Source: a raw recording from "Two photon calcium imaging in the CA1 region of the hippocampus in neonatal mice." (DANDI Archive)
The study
The authors image hippocampal CA1 with a two-photon microscope in unanaesthetised, head-fixed mouse pups 5 to 12 days old, usually recording spontaneous movements too. They ask how the activity of pyramidal cells and inhibitory interneurons relates to the pup's own movements, and whether this changes with age.

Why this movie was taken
It is one of many spontaneous-activity recordings across pups and ages, and was not chosen for what it shows; it may be uneventful. The pup is wild-type (SWISS), postnatal day 9. GCaMP6s, from a virus injected into the ventricle at birth, is expressed in both pyramidal cells and interneurons and brightens when calcium rises; no marker separates the two types. Single grey panel, pyramidal cell layer. No stimulus is given. Logged movements: long at 20.3-42.8 and 46.0-57.1 s; unclassified at 3.8-5.4, 7.8-10.0 and 15.1-17.1 s. The clip is a 59.43 s excerpt (169 frames, about 0.35 s apart, each averaging 3 raw frames), so brief events are blurred. Pixels are nominally 1 µm after 2x enlargement. The authors corrected motion, but body movements can still shift the focal plane and mimic brightness changes. Edges are trimmed, light smoothing applied, contrast fixed; bleaching is uncorrected. The view may be rotated or mirrored.

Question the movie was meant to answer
Does the fluorescence of CA1 cells change over the minute, where and when, and does any change bear a relation to the logged movements?

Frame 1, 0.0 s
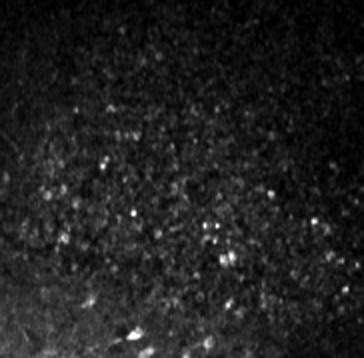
In this nine-day-old pup, the CA1 pyramidal layer is a tightly packed sheet of excitatory cell bodies, with GABAergic interneurons scattered in and around it. Spikes open voltage-gated calcium channels, and GCaMP6s brightens as calcium enters, then fades over a second or more, so each cell reports recent firing rather than single spikes. In younger rodents, twitches send sensory feedback through entorhinal cortex and thalamus to CA1, where it often triggers synchronous bursts. As perisomatic inhibition strengthens around this age, movement may instead be followed by reduced pyramidal firing. The recording tests how this pup's cells behave around its own movements.

No movement is logged until 3.8 s, and the network looks mostly quiet: most somata are faint, some as rings because the indicator is largely excluded from the nucleus, and only a few scattered cells or close pairs are bright. These could be firing or simply hold more indicator; one frame cannot say. Along one margin, larger bright cells, one with a long process, lie in hazier neuropil, suggesting the plane slants out of the packed layer there. They are possibly interneurons, but no marker confirms it. The opposite side is dim, probably from weaker expression or a different depth, so silence there means little.

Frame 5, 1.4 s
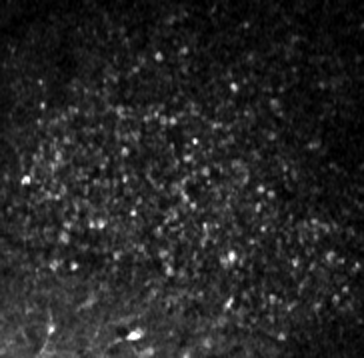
CA1 cells are now firing spontaneously before any logged movement, and a scattered set of them is being recruited one after another. Bright somata appear at different moments, some by 0.4 s, more at 0.7 and 1.1 s, spread through the packed layer rather than sweeping across it. One of two adjacent cells lights up first, and its neighbour follows by 1.4 s. This spread over about a second looks more like loosely coordinated drive, perhaps from entorhinal or CA3 input, than a single synchronous burst.

Several initially bright cells, including a close pair, fade over the same second, as GCaMP6s would after firing stops, so at least some were active rather than just rich in indicator. Along the hazy margin, a cell with processes at both ends emerges from 0.7 s, possibly an interneuron. Other somata hold position and stay bright, which argues against a large focal shift, though a small one could contribute. An unlogged twitch cannot be excluded.

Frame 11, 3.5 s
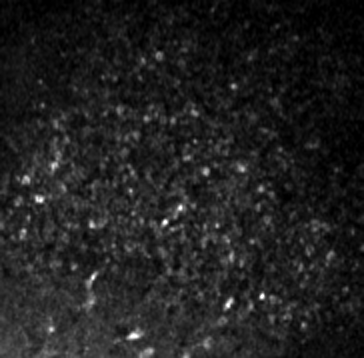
CA1's loose bout of firing peaks at about 1.8 s and then winds down, while a smaller, different set of cells takes over. Many somata active at 1.4 s dim gradually from 2.1 s onward, as GCaMP6s does when firing stops and calcium is cleared. Meanwhile others start one at a time: a cell on the left flank of the packed layer at 2.1 s, a central cell at 2.8 s, and one close beside it only at 3.5 s. These staggered onsets fit sparse, loosely coordinated input better than a shared burst.

At the edge of the hazy neuropil, a spindle-shaped cell peaks around 1.8-2.1 s and then declines, while an elongated structure running toward the layer emerges at 2.8 s and is bright by 3.2 s. Both could be interneurons, though the latter might be a dendrite. Its rise precedes the movement logged at 3.8 s, but one coincidence cannot link them. Onsets alongside fading neighbours argue against a focal shift alone, though a slight one could add to the broad dimming.

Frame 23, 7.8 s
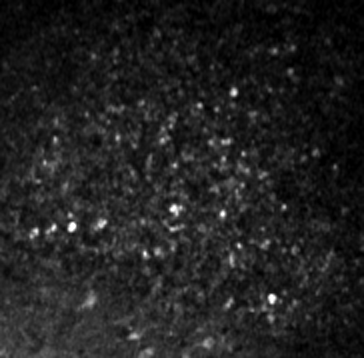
The neuropil at the hazy margin follows the first logged movement (3.8-5.4 s) before most of the packed layer does. Its glow has been falling since about 1.8 s, turns upward within about half a second of movement onset, gains roughly 15% by 5.0 s and sinks again through 7 s, after movement has stopped. Calcium entering dendrites and axons with movement-related input would do this, though the image softens at 4.2-5.0 s, so a focal shift could contribute. Meanwhile bright somata from 3.5 s, including the central pair and the left-flank cell, fade; their decline is partly calcium clearance from earlier firing, so it does not prove movement-evoked inhibition.

Recruitment in the layer comes later. A few small somata, mostly central, appear by 5.3 s, and three widely separated cells brighten strongly between 5.7 and 6.4 s, beginning within a second of the movement's end. The two in the left and central layer stay bright in place to 7.8 s, which favours real calcium rises. A cell near the margin lights at 7.1 s and further left-flank cells by 7.4-7.8 s, so a new bout is starting slightly ahead of the next logged movement. The elongated structure fades while a cell body at its base persists, making a process more likely than a separate interneuron.

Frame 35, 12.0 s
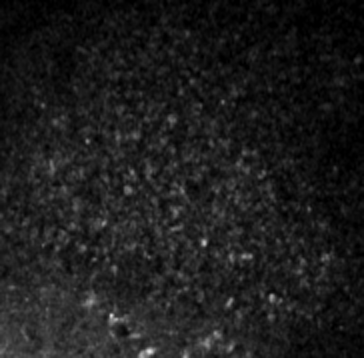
CA1 fires a broad bout spanning the second logged movement (7.8-10.0 s), about as widespread as the one that came before any movement, then falls quiet. By 8.5 s dozens of somata across the packed layer are bright, and by 9.2 s others have joined while some of the first, including the brightest left-flank cell, are already fading. Staggered recruitment over about a second suggests a barrage of input, possibly sensory feedback from the movement, rather than one synchronous burst. Because recruitment had begun before 7.8 s, the movement may have added to ongoing drive. The hazy neuropil turns upward only as movement starts and gains about 17% by 8.8 s, consistent with active axons and dendrites, though out-of-focus cells could contribute.

From about 9.6 s, while movement is still logged, most cells fade together with a time constant of about one and a half seconds, at a pace expected of calcium clearance, with few replacements: a close pair peaks around 9.9-10.6 s, and one soma lights by 11.7 s. Feedback inhibition might help end the bout, but waning input would look the same. Several marginal cells, possibly interneurons, outlast the layer's decline. Persistent landmarks make a large focal shift unlikely, though a new bright spot beside a dark rounded gap at that margin could reflect a small one.

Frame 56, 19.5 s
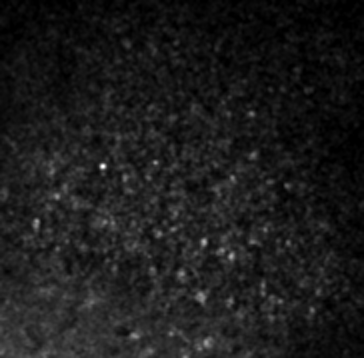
CA1 falls to a very low level of activity, then produces another scattered but smaller bout late in the third logged movement (15.1-17.1 s). In the lull only isolated cells fire: one soma in the left-central layer flares at 12.4 s, stays bright to about 13.4 s and decays over the next three seconds, and a handful of others light near 12.7 s, with no movement logged, so some activity needs no detected movement. By 14-15 s almost no somata are active.

The hazy neuropil starts to brighten at 15.9 s, about 0.8 s into the movement, and gains roughly 14% by 17.3 s; separate somata across the layer follow from 16.3-16.6 s and many are bright by 17.0 s. The lag would suit delayed sensory feedback, or inhibition at movement onset that then lifts, but spontaneous drive could coincide. Softening at 15.6 s suggests motion or a focal shift, which may exaggerate the contrast.

The neuropil sinks back within about two seconds of the movement ending. Several layer cells fade by 19.5 s while one stays bright, probably from continued firing. Others join after movement ends, including a left-flank cell by 18.4 s and, by 19.5 s, a cell already active at 12.0 s, so firing is prolonged and cells are reused. The bright spot beside the dark gap was gone by 13.4 s, so it was transient activity or a focal shift.

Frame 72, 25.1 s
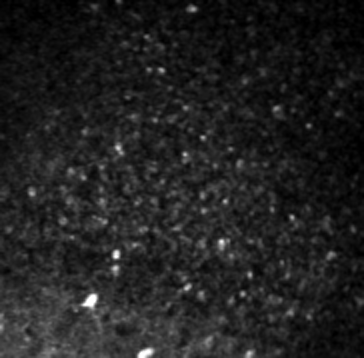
CA1's neuropil brightens as the long movement begins (logged from 20.3 s), a small bout follows in the packed layer, and a large cell at the hazy margin then becomes brilliant. The hazy neuropil starts rising at 20.5 s and gains about a fifth by 22.3 s, as movement-related input to dendrites would produce. Two central somata cannot all be credited to the movement: one was already bright at 19.8 s, before it began, while its neighbour peaks at 21.2 s. By 21.9-22.3 s a tight left-central cluster and other scattered cells are bright. Most fade by 24.1 s, as expected once firing slows and calcium clears.

The marginal cell, a faint haze at 19.5 s, is distinct by 22.6 s and brilliant with processes from 23.7 to 25.1 s. Its size, position and branching suggest an interneuron, unproven without a marker. Its rise as the layer dims would suit recruited inhibition, but waning input would also explain the decline. The sharpening of nearby processes and of another marginal cell over the same second means refocusing may account for part of the rise, though the dark gap persists.

By 25.1 s a different set of layer cells lights, including on the formerly dim side, so that cell's brightness does not go with a silent network; a depth shift may contribute to the new cells.

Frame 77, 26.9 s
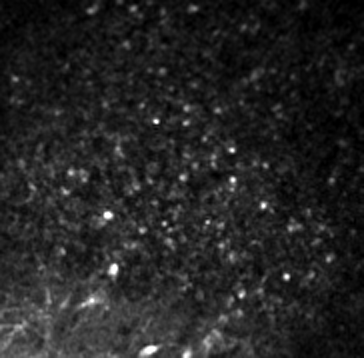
As the long movement continues, CA1 cells keep switching on one by one, but the plane now seems to shift in depth, so not every change here is firing. In the packed layer, a cell beside the margin brightens between 25.8 and 26.2 s, showing a short process, while its close neighbour fades. A left-central soma follows at 26.5 s, and several scattered somata on the opposite flank light between 26.2 and 26.9 s. Such staggered onsets fit continued sparse input, whether movement feedback or internal drive.

The large marginal cell collapses from brilliant to a thin, streaked remnant between 26.2 and 26.9 s, probably too fast for GCaMP6s decay alone. Branching processes, likely dendrites, sharpen in the neuropil around it, and the nearby dark gap fades, all suggesting that a different depth came into view. Part of its earlier brilliance was therefore probably focus, so recruited inhibition cannot be read from it. The neuropil's further jump in brightness over the same second is ambiguous for the same reason. Focus could also contribute to the new layer somata, especially those appearing only at 26.9 s.

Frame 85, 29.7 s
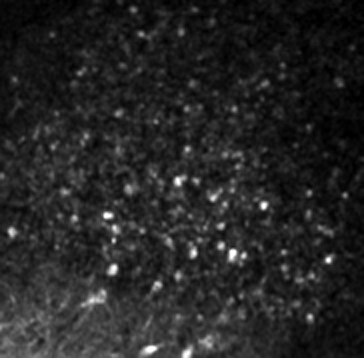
CA1's packed layer passes from sparse firing into a broader bout about nine seconds into the long movement, so continued movement does not hold the network in one state. Up to 28.3 s only scattered cells switch on: a central soma rises from 27.2 s and stays bright, and one of a close pair nearer the margin follows by 27.6 s. Its partner lights about a second later, at 28.7 s, and is the brighter by 29.0 s as the first begins to dim, so the two fire in turn rather than together. Several central and left-central somata then join at 29.4-29.7 s, while cells farther from the margin have faded since 26.9 s. This staggered build-up suggests a fresh wave of input, perhaps from a new twitch within the movement or from internal drive.

Two left-central somata stay bright in place throughout, arguing against focus alone. However, the dendrite-like processes in the hazy neuropil blur by 29.7 s, suggesting another depth shift, so cells new only in that frame are less certain. The large marginal cell has not returned, so its activity cannot be judged.

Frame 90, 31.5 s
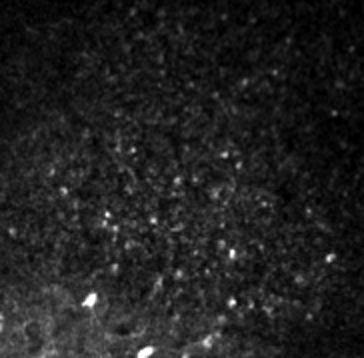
CA1's bout subsides over about two seconds while the long movement continues, so ongoing movement does not by itself sustain firing. A central soma toward the dim flank has faded by 30.4 s, and the left-central cells dim more gradually. This decline begins before any obvious change of plane and suits calcium clearance after firing slows. A central soma near the margin and one on the opposite flank stay bright longer, probably through continued or stronger firing. New recruitment is sparse: a central soma emerges at 31.1 s and is brighter by 31.5 s.

Between 30.8 and 31.1 s, what is probably the large marginal cell changes from an irregular haze with processes to a compact, brilliant body. The dark gap reappears beside it, and a soma-like spot nearby now looks like a process, so the tissue has probably shifted back toward its earlier depth. The cell's return therefore does not show new firing or recruited inhibition; it may have been active, or simply indicator-rich, while out of focus. The new soma at the margin is similarly uncertain.

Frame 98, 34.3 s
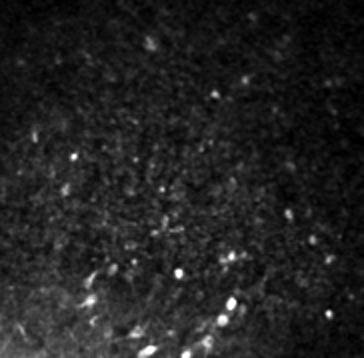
CA1 finishes its earlier bout, and a different, sparse set of cells takes over while the long movement continues. The left-central trio and the nearby central soma fade by 32.5 s, as expected when firing slows and calcium clears. In the layer near the margin, one cell brightens from 31.5 to 32.5 s and stays bright, and its neighbour follows, becoming strongest by 34.3 s. At 34.0 s, a central soma flares, along with cells on both flanks. These staggered onsets suggest loosely coordinated input rather than one synchronous burst.

The tissue meanwhile moves between two depths. The large marginal cell loses its compact form at 31.8-32.5 s, regains it at 32.9-34.0 s and loses it again at 34.3 s; the dark gap and neighbouring cells change in step. Its flickering is therefore mostly focus. The sustained marginal pair spans both depths, and the central flare begins while the marginal cell still looks compact, so both are probably real calcium rises.

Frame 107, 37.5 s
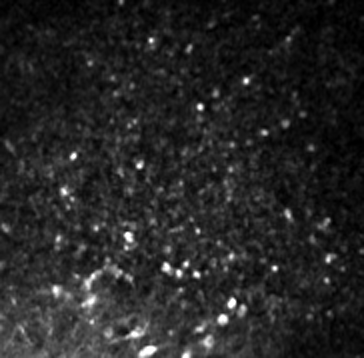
CA1 moves from a few persistently active cells into a new scattered bout about 16 seconds into the long movement. From 34.7 to 36.1 s recruitment is slow: one left-central soma brightens by 35.4 s, and a third cell emerges beside the sustained marginal pair, while a cell on the opposite flank dims gradually, as calcium clearance would produce. The central soma stays bright until 36.8 s, probably through repeated firing, and its neighbour joins by 36.4 s. Another left-central cell follows at 36.8 s, then more somata across the layer by 37.5 s. This build-up again suggests loosely coordinated input; continuous movement alone does not explain its timing.

The dark gap and the angular cell beside it stay in view from 34.7 to 37.1 s, so the earlier onsets are probably real calcium rises. An arc of cells or processes around a second dark space, possibly a vessel, is faint from about 35 s and brightens at 37.1-37.5 s as the large marginal cell becomes brighter and other cells appear near it. The plane may be starting to move again by then, making cells new only at 37.5 s, including several on the dim side, less certain.

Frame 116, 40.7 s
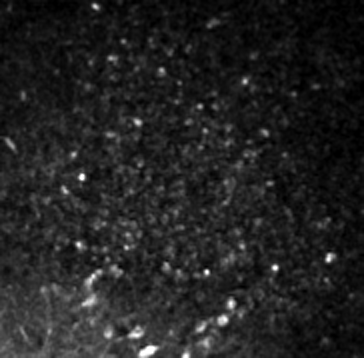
CA1's bout holds for about two seconds while its members change, then subsides from about 39.6 s although the long movement continues, another sign that ongoing movement does not by itself sustain firing. Cells drop out at different times: the brightest left-central soma and most of a small central group dim from 38.2 s, while one member of that group and several opposite-flank cells stay strong to 38.9 s before declining. These flank cells keep their signal through a change of depth, so the activity on the dim side was probably at least partly real.

At 38.2-38.6 s, cells beside the arc brighten as the large marginal cell and dark gap change shape, so focus probably contributes. The arc persists afterwards as closely spaced bodies, suggesting cells lining a possible vessel.

New recruitment keeps the total up: a left-flank cell is bright by 39.6 s and stays so, another soma nearer the arc follows by 40.3 s, and a central one by 40.7 s. The marginal landmarks are steadier by then, favouring real calcium rises from input or internal drive. The hazy neuropil also gives a brief second rise, peaking near 40.0 s.

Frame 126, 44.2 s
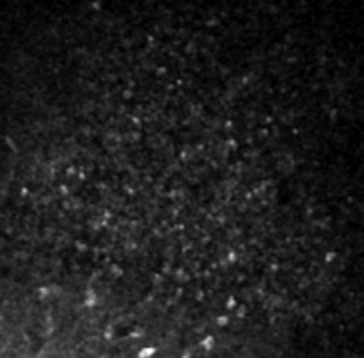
CA1 quiets to its lowest level for many seconds as the long movement ends (logged until 42.8 s), with a few cells still switching on. The hazy neuropil fades first and most, losing about a sixth of its signal between 40.3 and 42.5 s and continuing down after movement stops. The left-central soma bright at 41.4 s and the small central soma nearer the margin fade by 43.2 s, and the left-flank cell dims more irregularly, consistent with firing slowing and calcium clearing. Decline begins before movement stops, so its logged end is not the sole cause; waning input or inhibition could contribute, and the movement itself may have weakened before its logged end.

Two neighbouring somata on the opposite side of the layer rise at 41.4-41.7 s, one staying visible to 44.2 s, and another left-flank cell appears by 43.2 s, after movement ends. No widespread rebound follows within this short window.

The large marginal cell and dark gap stay recognisable, arguing against a large depth shift, but softening at 42.5 s and a new row of small bodies by 43.2 s suggest a slight one. The arc's upper part thins to a strand reaching one bright body, so some of it may be that cell's process rather than separate vessel-lining cells.

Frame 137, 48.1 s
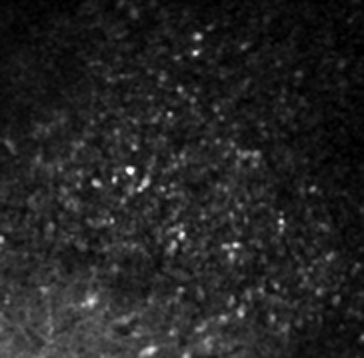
CA1 sinks further during the pause in movement, then its neuropil and a scattered set of somata brighten over the first two seconds of the new long movement (logged from 46.0 s). During the pause only isolated cells fire: a soma in the upper left-central layer is bright from 44.9 to 46.0 s and fades by 46.7 s, while one near the margin brightens by 44.9 s and persists.

The hazy neuropil is at its lowest just as movement starts, turns upward within about 0.3 s and gains more than a quarter by 48.1 s, the clearest such rise at a movement onset so far. By 46.7 s a few new somata appear, including one far from the margin. A left-central cluster emerges at 47.4 s and is brilliant by 47.8-48.1 s, when central and opposite-flank cells have also joined. Neuropil first, somata later resembles the build-up after 20.3 s and suits movement-related input arriving on dendrites, although internal drive could coincide. It offers no clear sign of net inhibition at onset, since the layer was already quiet.

Cells around the dark gap change shape and neuropil processes sharpen, so a depth shift may contribute, especially to cells new at 48.1 s. The left-central cluster's progressive rise, and the far soma's persistence since 46.7 s, favour real calcium increases.

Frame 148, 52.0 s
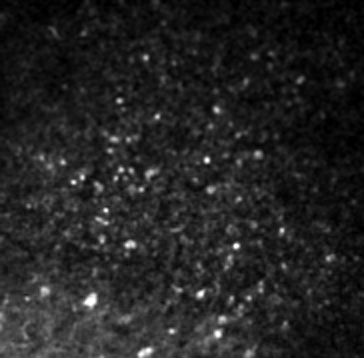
CA1 passes from one bout to another within the second long movement, again showing that continuous movement does not hold it in one state. The first bout breaks up unevenly: the far pair and central group fade between 48.8 and 49.5 s, as calcium clearance would produce, while the left-central cluster stays bright to 50.6 s, probably through further firing. A new set then joins, with a left-flank pair and a central soma by 50.9 s and many more across the layer by 52.0 s. One close pair nearer the margin climbs steadily from 50.6 s. Such staggered recruitment suits fresh input, perhaps from another twitch or internal drive.

Depth still intrudes: the large marginal cell is sharp at 48.5-49.2 s, abruptly hazy at 49.5 s and sharp again by 50.2 s. The cluster's brightest soma gives way to smaller spots at 50.9 s, as processes elsewhere change, so part of that turnover may be focus. Landmarks then stay similar to 52.0 s, making the last recruits more probably real calcium rises.

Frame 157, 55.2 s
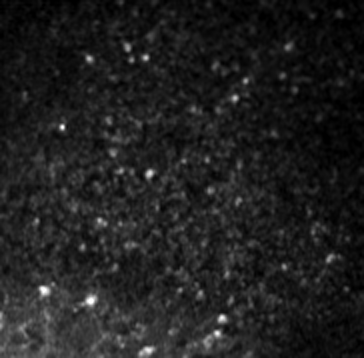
CA1's bout subsides over about three seconds while the second long movement continues, and a smaller set of cells takes over. Left-flank and central somata fade by 53.1 s, as does the close pair nearer the margin. The plane shifts at about that time: the large marginal cell shows a process and nearby dendrite-like branches sharpen. Yet the pair stays dim after that cell regains its compact form at 54.5 s, so calcium clearance after firing slows probably explains much of its decline.

One left-central soma does the opposite, flaring at 52.4 s and staying bright through both focal changes before dimming by 55.2 s, probably through repeated firing. Farther from the margin, a pair emerges by 53.8-54.1 s, a left-flank cell lights by 54.1 s, and several others by 55.2 s. This suggests sparse, staggered input, though depth may contribute to the latest cells. The second marginal cell's sharpening at 54.5 s is likewise ambiguous and does not establish that inhibition ended the bout.

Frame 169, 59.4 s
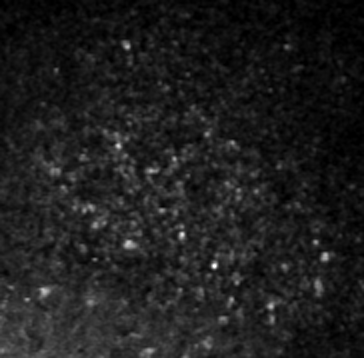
CA1 produces one more staggered bout in the last second or so of the long movement, then quiets after it ends (logged to 57.1 s). A left-flank pair and a far soma strengthen by 55.9 s; a central soma and a close pair nearer the margin flare by 56.6 s, and other cells join by 57.3 s. Most then fade together through 58.7 s, as calcium clearance would produce. The hazy neuropil holds until 57.3 s and then drops by more than a tenth within about a second of the movement's end. Some somata were already declining by 57.3 s, so stopping movement need not have ended the bout. New somata at 59.4 s show firing continuing at rest.

The large marginal cell dims to a haze from 55.9 s, while a beaded process appears nearby at 57.3 s and is gone by 58.7 s. A depth shift probably contributes, so reduced interneuron firing cannot be inferred.

Over the minute, the neuropil rose within a second of every logged onset and fell around the end of each movement. Somatic bouts were tied more loosely: they often built during movement, but also formed without it and faded while it continued. Neither pattern proves feedback or inhibition.

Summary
CA1 pyramidal cells and interneurons fire on input from entorhinal cortex, CA3, thalamus and local circuits; GCaMP6s reports their firing as calcium that rises quickly and clears over a second or more. At this age the network fired intermittently, in sparse, staggered bouts that recruited scattered somata over a second or two, rather than in single synchronous events. The two broadest were alike, each with about 13-14% of some 400 detectable somata active at once: one before any logged movement (1.1-2.8 s) and one around the second movement (8.5-9.2 s). Bouts near 30 s and 37.5-39.6 s reached about 12%; those near 17.0, 22.3, 48.1, 52.0 and 57 s were smaller. Between them most somata dimmed over two or three seconds, as expected when firing slows and calcium clears; the deepest lulls were at 14-16 s and 45.5-46.5 s. More than a third of the somata took part in more than one bout. The neuropil at the hazy margin behaved differently, rising and falling with movement. Large cells there, possibly interneurons, changed markedly, but repeated depth shifts explain much of that, so how inhibition took part stays unknown.

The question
Partly answered. Fluorescence clearly changed, in individual somata scattered through the packed layer (compare the bout at 8.8 s with the lull at 15.2 s) and in the hazy neuropil. The neuropil bears the clearer relation to movement: it turned upward within about a second of all five logged onsets, gained roughly 15-30% over one to two seconds, and declined around the end of each. Somata were tied more loosely. The first movement brought only a few cells at its end; bouts built late in the third movement and about two seconds into each long one, but cells also fired before any movement (1.4 s), recruitment at 7.1-7.4 s preceded the second movement, and bouts faded while movement continued (31.5, 40.7, 55.2 s). The share of active somata hardly differed between movement and rest (about 7% and 6%). Depth shifts that accompany movement could produce some of the neuropil change, though its ramp and slow decay fit calcium. Five movements cannot separate feedback, internal drive and inhibition. In two other recordings of this pup, two of three long movements that began within the clip opened with a similar neuropil rise.

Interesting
1. The neuropil followed movement more closely than the cell bodies did. Dendrites and axons may carry movement-related input that inhibition keeps from firing many somata, or brain motion may change the depth in view. Somatosensory stimulation does reach the hippocampus of anaesthetised neonatal rats (PMC10217913). Confident of the relation in this clip, unsure of the cause. Test: a calcium-insensitive second fluorophore to report depth, and axon-targeted GCaMP in entorhinal afferents.

2. Bouts recurred at irregular intervals of about four to ten seconds, including within single long movements, with no regular period. CA1 may need time to recover after each bout, or each may follow a separate twitch. Moderately sure of the recurrence, unsure of the cause. Test: limb EMG with local field potential recording, and silencing of sensory feedback. Neighbouring somata were no more correlated than distant ones, so there is no sign of locally shared input.

3. Cells or processes bordered dark spaces, in an arc (about 35-40.7 s) and around the marginal gap (34.7-44.2 s). These spaces may be vessels with adjacent neurons, or simply unlabelled tissue crossing the plane. Low confidence. Test: a plasma dye, an interneuron marker and fast volumetric imaging, which would also separate calcium from focus.

